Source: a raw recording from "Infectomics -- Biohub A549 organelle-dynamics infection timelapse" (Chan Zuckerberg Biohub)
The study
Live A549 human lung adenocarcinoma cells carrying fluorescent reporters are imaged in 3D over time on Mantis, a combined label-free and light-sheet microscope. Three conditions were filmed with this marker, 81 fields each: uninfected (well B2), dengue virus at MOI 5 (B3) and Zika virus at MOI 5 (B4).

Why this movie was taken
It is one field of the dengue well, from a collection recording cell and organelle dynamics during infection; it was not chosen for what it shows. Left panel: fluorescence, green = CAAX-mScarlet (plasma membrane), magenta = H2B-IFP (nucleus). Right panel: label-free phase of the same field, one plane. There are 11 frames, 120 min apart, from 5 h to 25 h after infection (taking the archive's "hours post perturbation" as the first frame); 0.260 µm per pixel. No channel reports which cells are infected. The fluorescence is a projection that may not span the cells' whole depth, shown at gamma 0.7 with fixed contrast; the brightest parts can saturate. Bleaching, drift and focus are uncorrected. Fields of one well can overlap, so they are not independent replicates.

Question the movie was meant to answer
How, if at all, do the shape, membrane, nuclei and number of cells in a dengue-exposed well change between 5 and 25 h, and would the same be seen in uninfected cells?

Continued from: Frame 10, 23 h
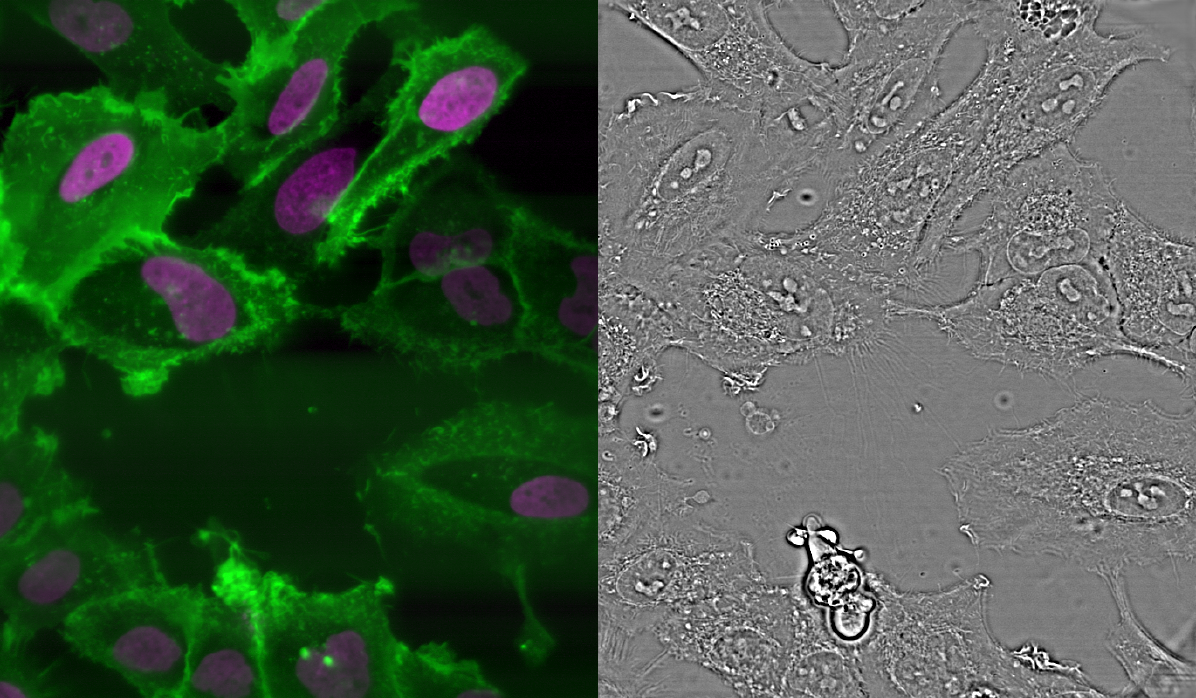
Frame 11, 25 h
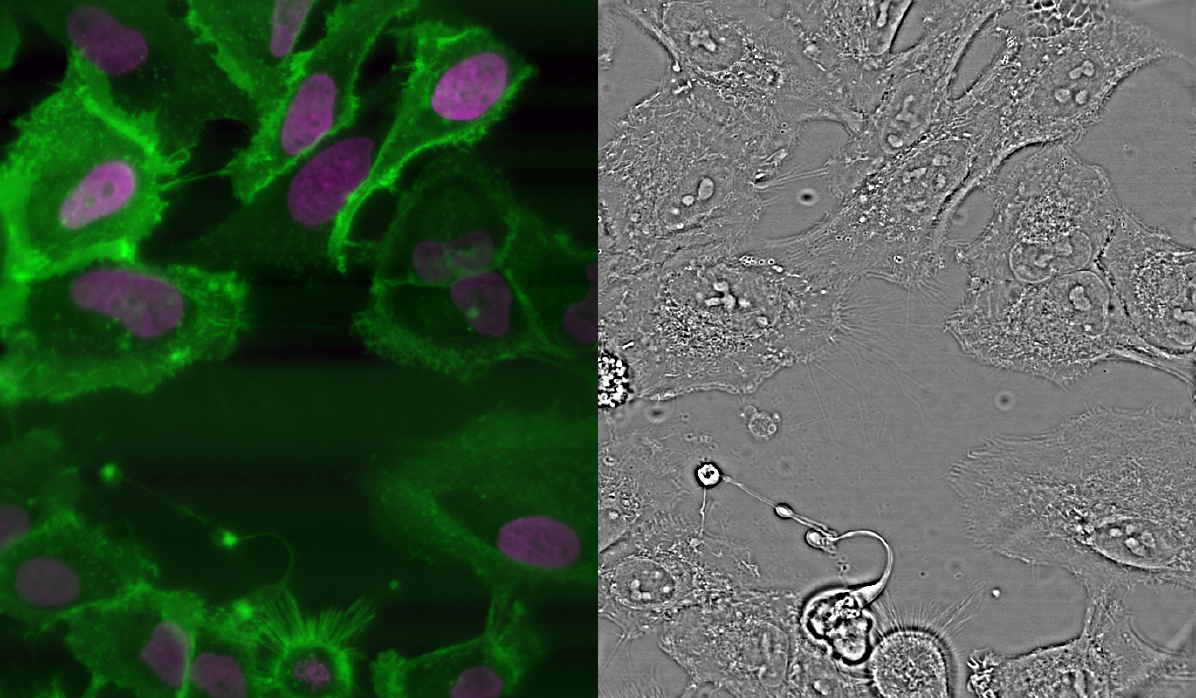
A third cell appears to enter mitosis, right beside the dead one. The lower cell that carried CAAX puncta over its nucleus at 23 h has probably rounded onto a fan of retraction fibres, and its smooth, finely granular body lacks the dead cell's refractile blebs. Its small H2B patch resembles the rounded cell at 5 h, so the projection probably misses much of its chromatin; the stage is unclear.

The dead cell's remains now trail a long, beaded CAAX-lined thread, perhaps membrane drawn out by attached neighbours or a late apoptotic protrusion. A refractile round body at the left edge is probably a second dying cell: an overlapping field of the same well shows a flat cell with an intact nucleus there at 23 h, reduced to a granular body with small dense H2B fragments at 25 h.

Survivors still leave the gap open: the central cell moves its nucleus about 16 µm farther left, smoothing its ruffled edge, while the bright cell retracts, leaving a thin tether.

By 25 h, one likely death and a probable second accompany continued division and motility. A cell in an uninfected field collapsed in the same way between 23 and 25 h, so neither death can be attributed to dengue.

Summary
These A549 cells form a loose, motile sheet in which protrusion, adhesion and contractility constantly remake contacts, while division and death change cell number. A cell rounded at 5 h had become two daughters by 7 h. A second, probably in late prometaphase or metaphase at 11 h, had divided and re-flattened by 13 h. From 5 to 21 h some cells moved 15–60 µm between frames, probably by actin-driven protrusion, and joined along toothed CAAX seams (15 h) that later thinned to tethers (19 h). Some nuclei bent or lobed, then partly recovered, probably through mechanical deformation. Between 19 and 21 h one flat cell, which had carried a possible micronucleus since 9 h, collapsed into a shrunken body with clumped H2B, probably by apoptosis; its chromatin was reduced to faint granules by 23 h, and its remains trailed a beaded thread by 25 h. Survivors left the gap open. At 25 h a third cell rounded on retraction fibres, apparently entering mitosis, and a second cell probably died at the field edge.

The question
This movie answers partly: it describes a dengue-exposed field but cannot identify dengue's effect, because infection status is unknown. Shape and membrane changed continually through migration, spreading and ruffling, without a uniform trend. Most nuclei stayed smooth or reversibly deformed; one fragmented in a likely death (21 h). About 16 nuclei were visible at 5 h and 17 at 25 h, but cells crossed the field edge, so this does not measure growth.

Three uninfected fields show the same kinds of behaviour: ruffling, migration, lobed nuclei, mitosis (for example 7, 13 and 21 h) and one likely death between 23 and 25 h with fragmented H2B. H2B signal falls over time in both wells, so that decline is not an infection effect. The fields differ in crowding: the uninfected ones held about 13, 21 and 13 nuclei at 5 h and 28, 22 and 22 at 25 h and became almost gap-free, whereas this field kept an open gap. Starting densities differ and the fields are few, so this is a lead, not a dengue effect. In other work, A549 cells infected with dengue 2 at MOI 5 looked much like mock cells at 28 h [PMC3966871], so the absence of a distinct change here would not mean absence of infection.

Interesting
1. One nucleus became lobed at 9 h, then nearly round at 11 h, keeping a small protrusion. This could reflect a compliant lamina under cytoskeletal force; lobed nuclei also occur in uninfected fields. Confidence is moderate, since projection truncates some nuclei. Full-depth H2B stacks with lamin A/C staining and myosin inhibition would test it.

2. The dead cell's remains trail a beaded CAAX-lined thread at 25 h. Apoptotic monocytes form beads-on-a-string protrusions that shed fragments lacking nuclear contents [PMC4490561]; this could be a similar structure, or membrane passively drawn out. The thread is clear; its origin is uncertain. Minute-scale imaging with annexin V, a caspase reporter and dengue staining would separate these.

3. The central cell retreated as its neighbour died, and the gap stayed open through 25 h. In cohesive epithelia, neighbours seal such sites with lamellipodia and actomyosin cables [PMC7810754]; weak junctions here, or retreat causing detachment, are possible. The open gap is certain, but causation is not. Laser ablation of single cells in infected and uninfected wells, with E-cadherin imaging, would test it.

